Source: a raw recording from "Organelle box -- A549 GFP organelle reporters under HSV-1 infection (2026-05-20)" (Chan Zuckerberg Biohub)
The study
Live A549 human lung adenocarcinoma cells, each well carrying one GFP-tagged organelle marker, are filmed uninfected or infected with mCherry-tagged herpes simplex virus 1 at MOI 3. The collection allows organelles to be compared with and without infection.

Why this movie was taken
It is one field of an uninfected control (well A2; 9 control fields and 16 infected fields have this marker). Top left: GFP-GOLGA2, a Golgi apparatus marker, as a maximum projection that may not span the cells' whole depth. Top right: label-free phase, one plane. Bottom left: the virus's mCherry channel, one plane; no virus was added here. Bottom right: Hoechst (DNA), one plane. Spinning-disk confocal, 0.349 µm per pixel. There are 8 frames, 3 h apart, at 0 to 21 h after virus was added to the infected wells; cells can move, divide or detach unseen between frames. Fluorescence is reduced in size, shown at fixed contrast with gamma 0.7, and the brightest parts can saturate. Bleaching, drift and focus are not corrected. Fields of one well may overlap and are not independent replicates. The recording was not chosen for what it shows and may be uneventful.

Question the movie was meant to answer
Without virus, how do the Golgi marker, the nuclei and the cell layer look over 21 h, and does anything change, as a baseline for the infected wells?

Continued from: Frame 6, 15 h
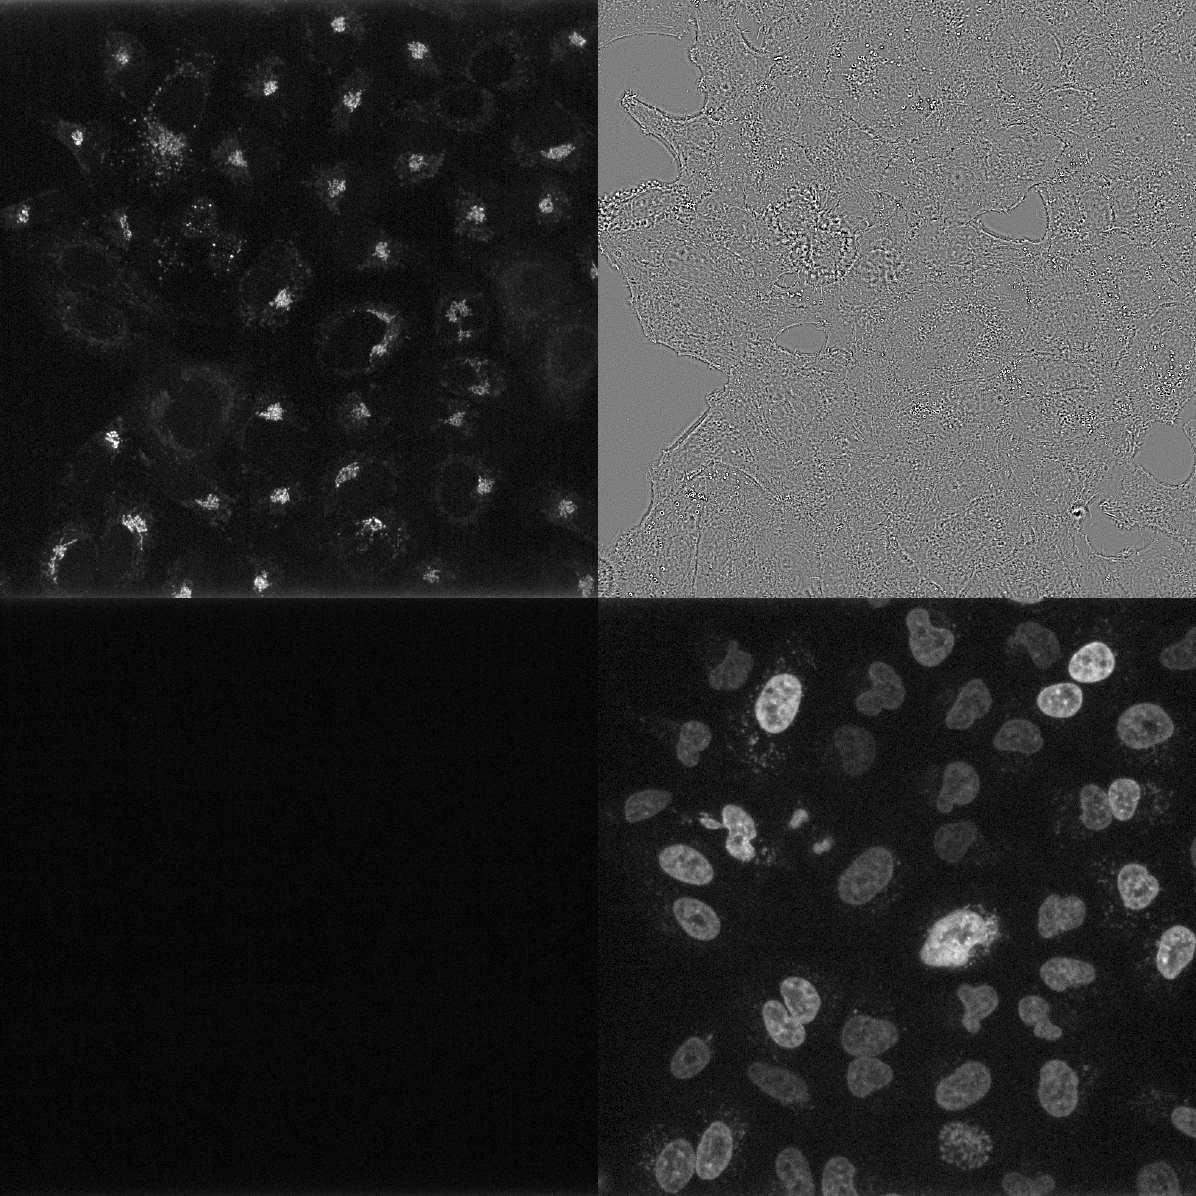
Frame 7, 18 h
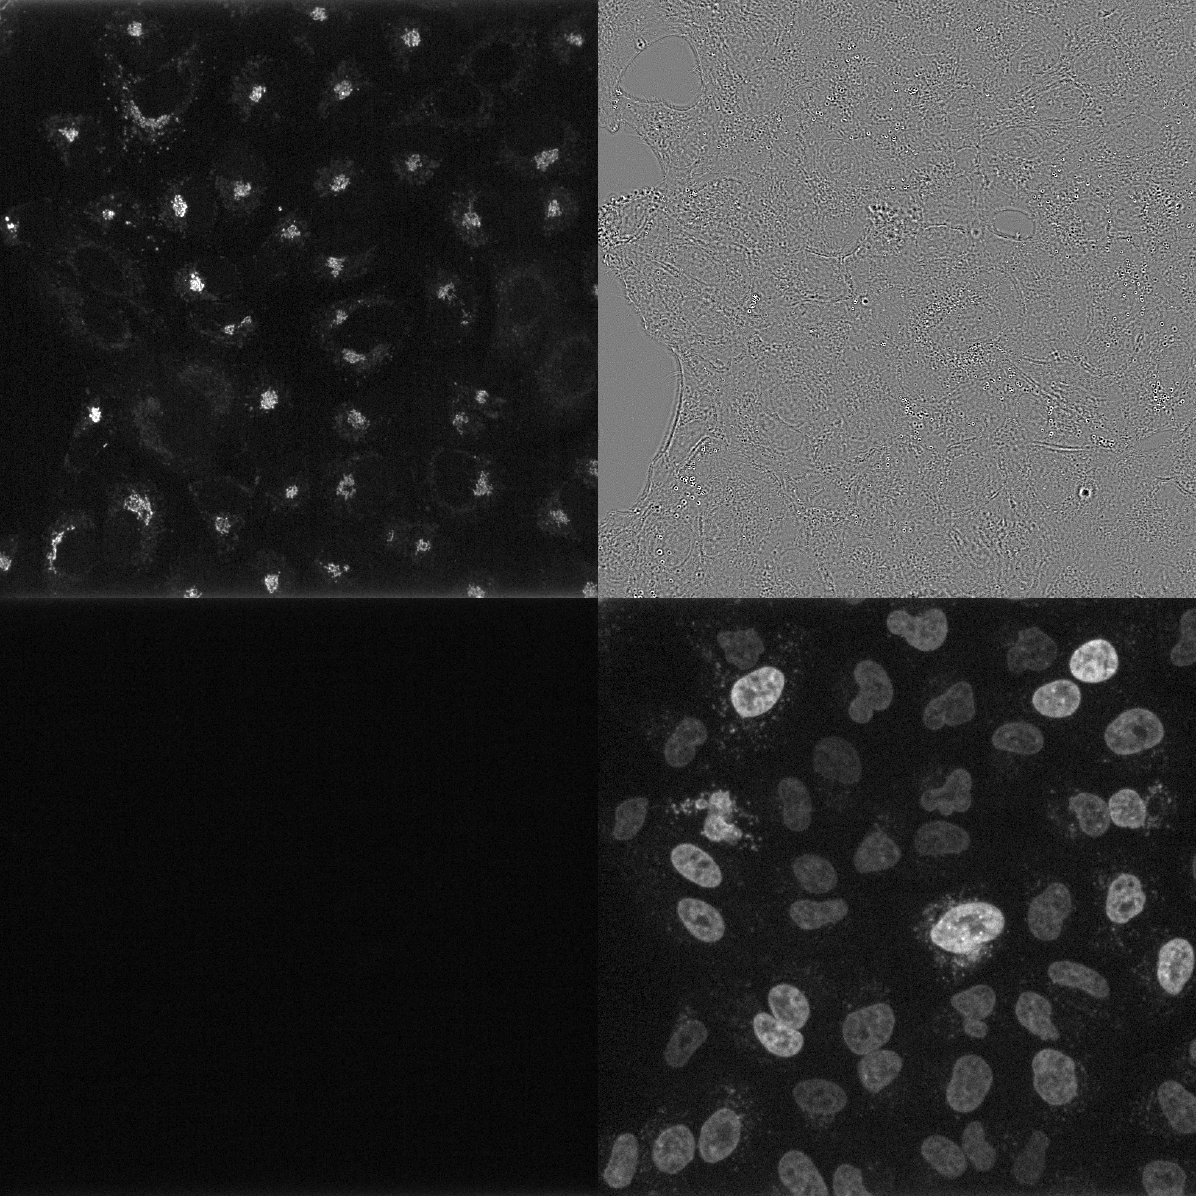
Divisions begun at 15 h have resolved, and the uninfected Golgi again regathers within 3 h. The blebbing telophase cell has flattened, and its field of puncta has given way to separate nuclei with compact GOLGA2. Beside it, one large nucleus has apparently been replaced by two, though these four daughters cannot be paired with certainty. The coarsely granular nucleus near the bottom has become two with patchy GOLGA2, supporting the prophase reading. The pair right of the central cell has tightened its spread Golgi, consistent with relinking.

Non-mitotic dispersal rearranges without resolving: much of the upper-left cell's GOLGA2 now forms a perinuclear crescent beside an intact nucleus, but many puncta remain and its overall spread has hardly changed. The central cell's Hoechst specks have moved with its Golgi to the nucleus's other side, strengthening the lysosome reading.

At left, an already misshapen, multilobed nucleus has become clumped and ragged, with more Hoechst specks around it, while its GOLGA2 has broken into a smaller patch and scattered puncta. The cell stays flat rather than rounding or blebbing, so nuclear deformation or early injury fits better than an ordinary mitosis. The rounded, blebbing cell beside it is a separate neighbour with a smooth, dim nucleus and a compact Golgi. Spreading closed more gaps; mCherry stays dark.

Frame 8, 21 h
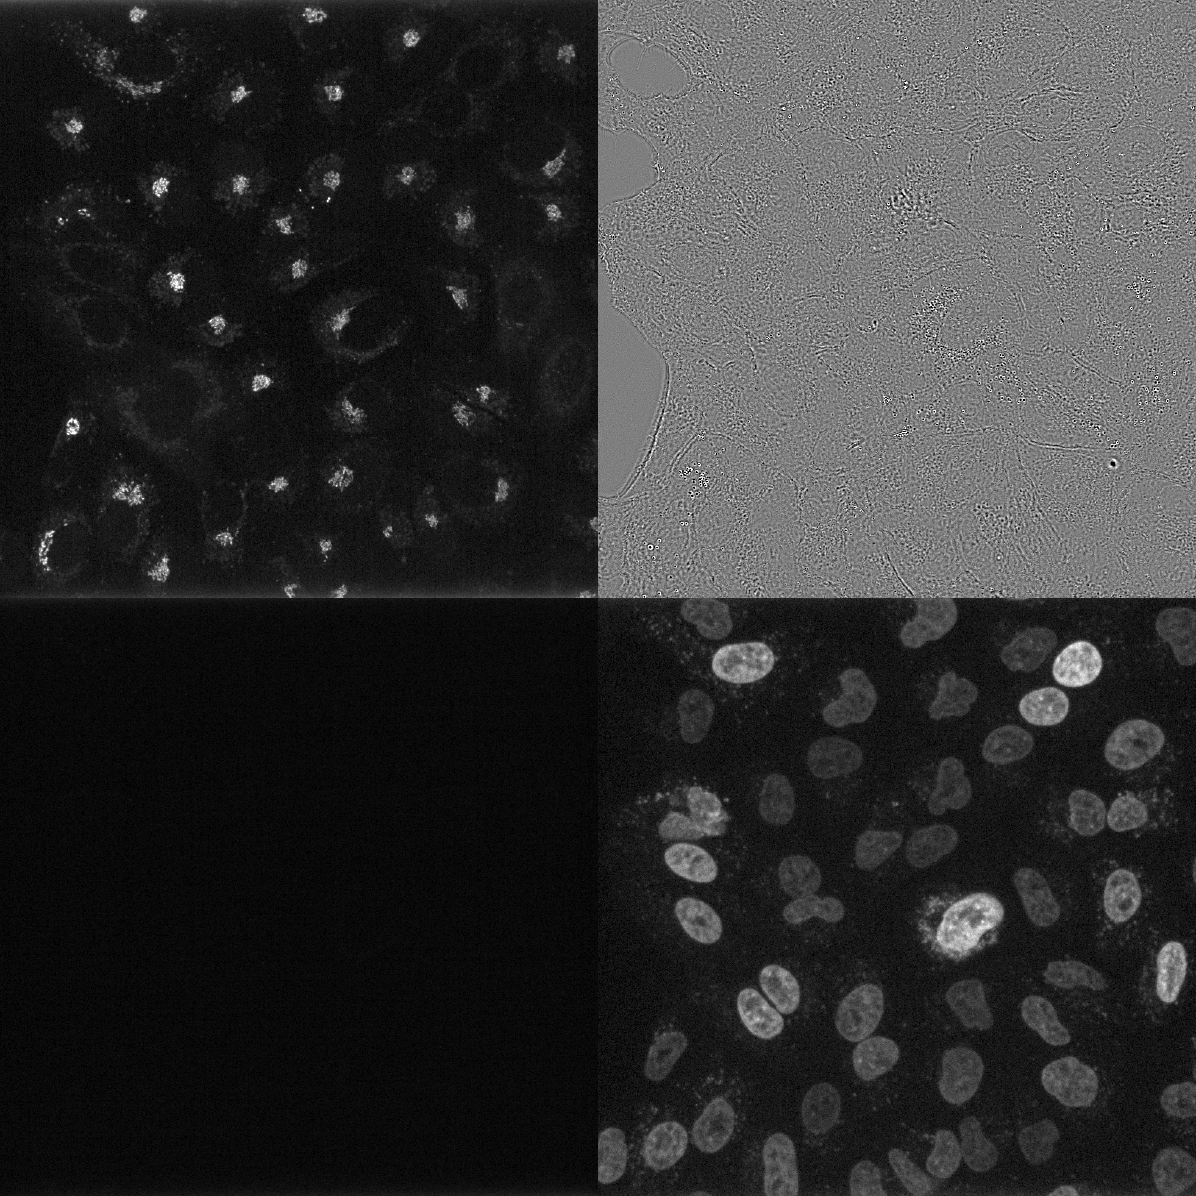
The cell near the left edge with the ragged nucleus now looks more like a survivor than a dying cell. Its chromatin has relaxed into smoother, overlapping nuclei or lobes while the cell stays flat, and GOLGA2 lies around it as small fragments. No mitotic rounding was caught, so reshaping of a nucleus that was already lobed fits as well as a faulty division. The rounded, blebbing neighbour that bordered it at 18 h, which had its own dim nucleus and compact Golgi, is no longer visible and probably moved out of the field or detached.

Elsewhere the Golgi is quiet: no clear mitotic figure is visible, and most cells hold one compact patch, though 3 h sampling can miss divisions. The central cell's two patches have joined into one elongated Golgi along one side of its nucleus, and its Hoechst specks have gathered there too, again fitting lysosomes. The upper-left cell's crescent has loosened again, so its dispersal fluctuates without division. The touching nuclei have parted slightly inside one shared GOLGA2 haze, still favouring binucleation.

Spreading has closed the small interior gap and narrowed those at the left; mCherry remains dark. As a baseline, mitotic fragmentation is transient, but dim, dispersed Golgi and misshapen nuclei also occur without virus.

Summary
Uninfected A549 cells kept growing and dividing while most held a compact Golgi. GOLGA2, which helps tether vesicles and link cis-Golgi stacks, marked one perinuclear patch in most interphase cells; other work attributes this position to dynein and microtubules. Spread islands became a nearly continuous layer: bare area fell from about 37% of the field at 0 h to about 4% at 21 h, as visible nuclei rose from roughly 30 to 50 through division and perhaps migration into view.

In mitotic cells the patch broke into puncta, at 9 h (two cells), 12 h (prometaphase) and 15 h (late anaphase or telophase). Compact patches returned by the next frame, although some daughters' Golgi stayed patchy at 15 and 18 h. A crescent-shaped Golgi beside a granular nucleus at 12 h preceded a division by 15 h, consistent with G2 or prophase unlinking. CDK1 phosphorylation of GM130, known to release p115 [PMC9263219], and its reversal probably contribute to this cycle but were not measured. A minority of cells showed dim or scattered GOLGA2 outside mitosis.

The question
The movie answers this partly. Without virus, most cells kept a compact GOLGA2 patch beside an intact nucleus throughout; the layer filled in (compare 0, 12 and 21 h), and mCherry stayed dark. The clearest Golgi change was mitotic and reversible (9 to 18 h). Scattered GOLGA2, lobed nuclei and a ragged nucleus also arose here, so none of these alone indicates infection. Sustained dispersal across many interphase cells would exceed this baseline; one infected field of the same set shows scattered puncta in most cells by 12 h, with gaps still open at 21 h, in line with known HSV-1 effects on the Golgi [PMC5572415]. Median nuclear Hoechst signal fell by about half over 21 h, including in cells that did not visibly divide, so staining strength should not be compared across times. Cell density rose, so infected fields should be compared at matched times and densities. One field, 3 h sampling and single-plane Hoechst cannot give the frequency of these states or follow every cell.

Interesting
1. Several cells combined a dim, diffuse haze with strong Hoechst, and daughters kept the haze (3 and 6 h). No focal patch was visible in them, so they may be a subclone with little or no tagged GOLGA2, the haze being partly cell background, and with less dye efflux (ABCG2 exports Hoechst [PMC5381900]) or more DNA. The association is fairly clear but not exclusive, since the central and upper-left cells are bright in Hoechst and have a marked Golgi; its cause is a guess. Test with endogenous GM130 staining, an untagged line, DNA content and an ABCG2 inhibitor.

2. The upper-left interphase cell's Golgi was loose at 6 h and scattered from 9 h, formed a partial crescent at 18 h, then loosened again, staying about two to four times as spread as a compact Golgi. Hoechst specks spread through the same region, suggesting weakened pericentrosomal gathering of Golgi and perhaps lysosomes. Confidence is high for the dispersal, low for the cause. Test with lysosome, microtubule and centrosome markers at shorter intervals.

3. One dim-GOLGA2 cell went from one visible nucleus to two touching nuclei by 6 h, still within one haze at 21 h. The two together held about the Hoechst signal of the single nucleus at 0 h, as in cells that divided, so failed cytokinesis is likely, but a boundary could be missed and one plane cannot exclude a hidden nucleus. Membrane labelling and minute-scale imaging would settle it; controls without Hoechst or laser exposure would test whether imaging contributes.

